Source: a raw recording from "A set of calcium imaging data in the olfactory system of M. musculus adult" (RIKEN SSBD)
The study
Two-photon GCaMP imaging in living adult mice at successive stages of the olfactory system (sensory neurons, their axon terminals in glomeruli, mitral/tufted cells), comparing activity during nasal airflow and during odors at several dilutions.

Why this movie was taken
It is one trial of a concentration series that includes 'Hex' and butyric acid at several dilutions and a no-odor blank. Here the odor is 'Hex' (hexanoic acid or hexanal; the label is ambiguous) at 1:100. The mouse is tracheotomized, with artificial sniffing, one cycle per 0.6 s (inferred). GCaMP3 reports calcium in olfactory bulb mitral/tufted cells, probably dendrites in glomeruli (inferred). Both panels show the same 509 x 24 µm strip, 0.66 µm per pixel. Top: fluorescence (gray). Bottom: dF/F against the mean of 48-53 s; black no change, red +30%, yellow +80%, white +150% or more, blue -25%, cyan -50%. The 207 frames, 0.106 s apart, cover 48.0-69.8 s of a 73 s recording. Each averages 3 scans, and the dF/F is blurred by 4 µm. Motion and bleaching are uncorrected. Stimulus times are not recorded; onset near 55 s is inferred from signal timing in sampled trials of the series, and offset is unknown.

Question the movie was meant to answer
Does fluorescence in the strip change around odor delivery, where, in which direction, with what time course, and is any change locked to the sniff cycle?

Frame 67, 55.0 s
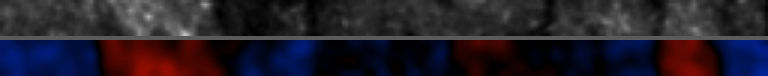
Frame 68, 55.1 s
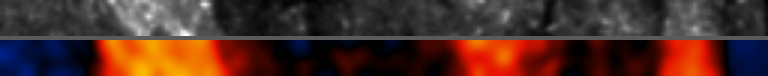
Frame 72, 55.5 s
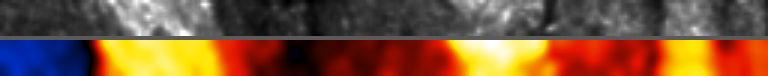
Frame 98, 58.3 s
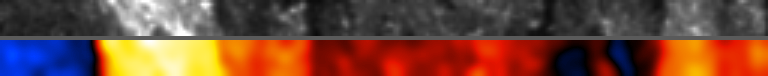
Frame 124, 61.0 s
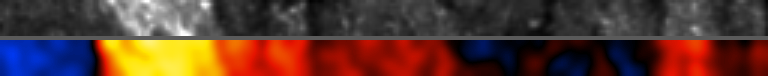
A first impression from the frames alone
Transient, silence, then a growing sniff-locked return after the probable odor end: possible release from input block. The third patch's mitral/tufted dendrites peak near 115% above baseline at 55.6-55.9 s, fall to about 4% by 59.6 s while the brightest patch stays driven, and remain silent until 62.9 s. After the brightest patch has lost half its drive, the third patch returns as sniff-timed bursts that grow from about 22% at 63.7 s to about 50%, then hold to the end. Simple adaptation to a constant stimulus does not predict a return stronger than the airflow rhythm just when odor should be falling. One possible account is that strong odor pushes this glomerulus's sensory neurons into depolarization block, or recruits strong inhibition, and a lower residual concentration lets them fire again with each sniff. The notes say the late signal grew with Hex strength in three trials, which fits residual odor.

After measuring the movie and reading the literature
Strong odor silences one glomerulus, which later returns
In one trial from one mouse, a small processing unit of the smell system responded to a strong odor, stopped responding while the odor apparently continued, and a few seconds after the odor apparently ended began responding again with each artificial sniff; the cause is untested.

Mitral and tufted cells relay smell from glomeruli to the brain. In this trial (Hex 1:100) one territory, P3, behaves as the first reader described. Its calcium signal jumps to about 115% above rest, falls to a few percent by 59.6 s, stays at or slightly below rest until about 63 s, then returns as bursts timed to the artificial sniff, growing from 22% to about 50%. Sniff modulation drops to 2-3% and recovers to 12-13% while the brightest neighbour stays modulated. Lateral shift and frozen frames were excluded, and five other ROIs agree.

The full pattern is rare. A return above the end-of-odor level occurs in 1 of 19 responding patch-trial pairs. In P3, a weaker decline with regrowth recurs in 2 of 3 other odor trials; the blank shows none. Within P3, the response retained late in odor rises from 3% to 34% to about 65% as Hex weakens, and the late level falls from 38% to 21% to 8%. Display clipping inflates the weak-dose fractions, but the gray panel keeps the order.

The proposed cause, release from input block, is untested: no sensory-axon signal, odor trace or repeat exists here. What could be tested went against it. Regrowth is as common where the response did not collapse (7 of 12 pairs) as where it did (4 of 7), and P4 at 1:100, equally silenced, does not return. P3 also dips and regrows at 1:8100 without silence, and returns no later after 1:100 than after 1:900. Recovery from adaptation under residual odor would also give a growing return, contrary to the reader's argument.

I favour dose-dependent adaptation in this channel with recovery under residual odor (about 50%; site and residual odor inferred). Evidence against it should be plain: late level rises with dose in only 2 of 4 patches. Inhibition (about 30%) is serious, because neighbours fall below rest and one rebounds after odor.

The nearest paper opened, PMC11908152, reports mitral/tufted glomeruli that respond less at higher concentration and favours inhibition; what remains new is the decline within odor and the later return. A 2009 paper on peripheral adaptation at high concentration may be closer but was not readable, nor was the source paper, whose Figure 6/S6 probably uses this trial (inferred from the file name).

Limits: one mouse, one trial per condition, and dose possibly confounded with trial order.

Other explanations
(a) Depolarization block of P3's sensory neurons with release, as proposed: about 12%. For: steepest decline at the strongest odor, loss of sniff modulation. Against: regrowth above 8 points occurs in 4 of 7 strongly declining pairs and 7 of 12 others, so it is not specific to silenced channels (retained fraction versus regrowth rho=-0.39, p=0.10; pairs share one field and are not independent). The most silenced pair, P4 at 1:100, does not return above rest. P3 dips and regrows at 1:8100 without silence. Return starts at 63.5 s after both 1:100 and 1:900, not later after the stronger odor.

(b) Inhibition of mitral/tufted cells or presynaptic inhibition of the input: about 30%. For: P0 is -12 to -19% during Hex and regrows 12-17 points after it; P4 falls to -15% and P6 to -13%; P3 dips to -5%; non-monotonic mitral/tufted glomeruli have been explained by inhibition (PMC11908152). Against: P3 stays near rest, not clearly below, late in odor (its low resting activity limits this), and its return climbs for ~3 s, while P0 recovers within about 1 s.

(c) Airflow drive returning: about 5%. Resting P3 modulation is only 2-3% and the blank has no late rise.

(d) Motion, bleaching, saturation or display: about 3%. Lateral motion excluded; axial drift not directly excluded.

(e) Trial order. Files run from strong to weak Hex (7, 9, 11), after butyric acid (5), without repeats. This qualifies every dose statement.

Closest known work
Nearest opened: PMC11908152 (passages). Same: two-photon mitral/tufted glomeruli in mice, many of which respond less at higher concentration, explained by inhibition. Differs: awake mice, and the drop is described as a smaller response, not rapid adaptation. Left as new: the decline within the odor and the later sniff-locked return, here in full form in 1 trial.

PMC6045664 (passages): sensory axon imaging; discusses sodium-channel inactivation limiting spikes at high odor. Same mechanism as proposed; no silence then return in the passages read.

PMC4672005 (passages): mitral/tufted spiking in awake mice; adaptation over sniffs resembles lower concentration. No comparable return in the passages read.

PMC5890244 (passages): raising the concentration of one odor could attenuate or reverse excitation in single cells.

PMC7335155 (passages): receptor antagonism between odors; a different effect.

Not read: Lecoq, Tiret and Charpak 2009, 'Peripheral adaptation codes for high odor concentration in glomeruli' (PMC6666444; cited in a check, not open), possibly closest by title; Storace and Cohen 2021 (PMC8454700; not open); PMC4585128 (abstract opening only), habituation after 30 s of odor.

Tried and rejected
Could raw-data processing have made it? Averaging 3 scans and 4 um blur cannot create seconds of silence and a 0.6 s rhythm. Taking dF/F against 48-53 s and not subtracting detector offset scale amplitudes, not the order of events. Clipping at +150% does affect the weak-dose peaks. The excerpt ends at 69.8 s, so the end of the return is unseen.

Return specific to silenced patches: not supported (4 of 7 versus 7 of 12). Late return growing with dose in general: not supported (2 of 4 patches). Airflow-only cause: rejected by the blank. Different processes early and late: rejected at 1:100 (r=0.92); correlations are lower at 1:900 (0.83) and 1:8100 (0.69). In butyric acid a bright spot near column 175 stays on while the rest of P3 falls, so P3 may not be one unit.

Correction: in the first draft the butyric ROI was not shifted by its 2.5 px offset; aligned, P3 retains 17%, with late level 17%. A phase-correlation attempt failed on a library argument and was replaced.

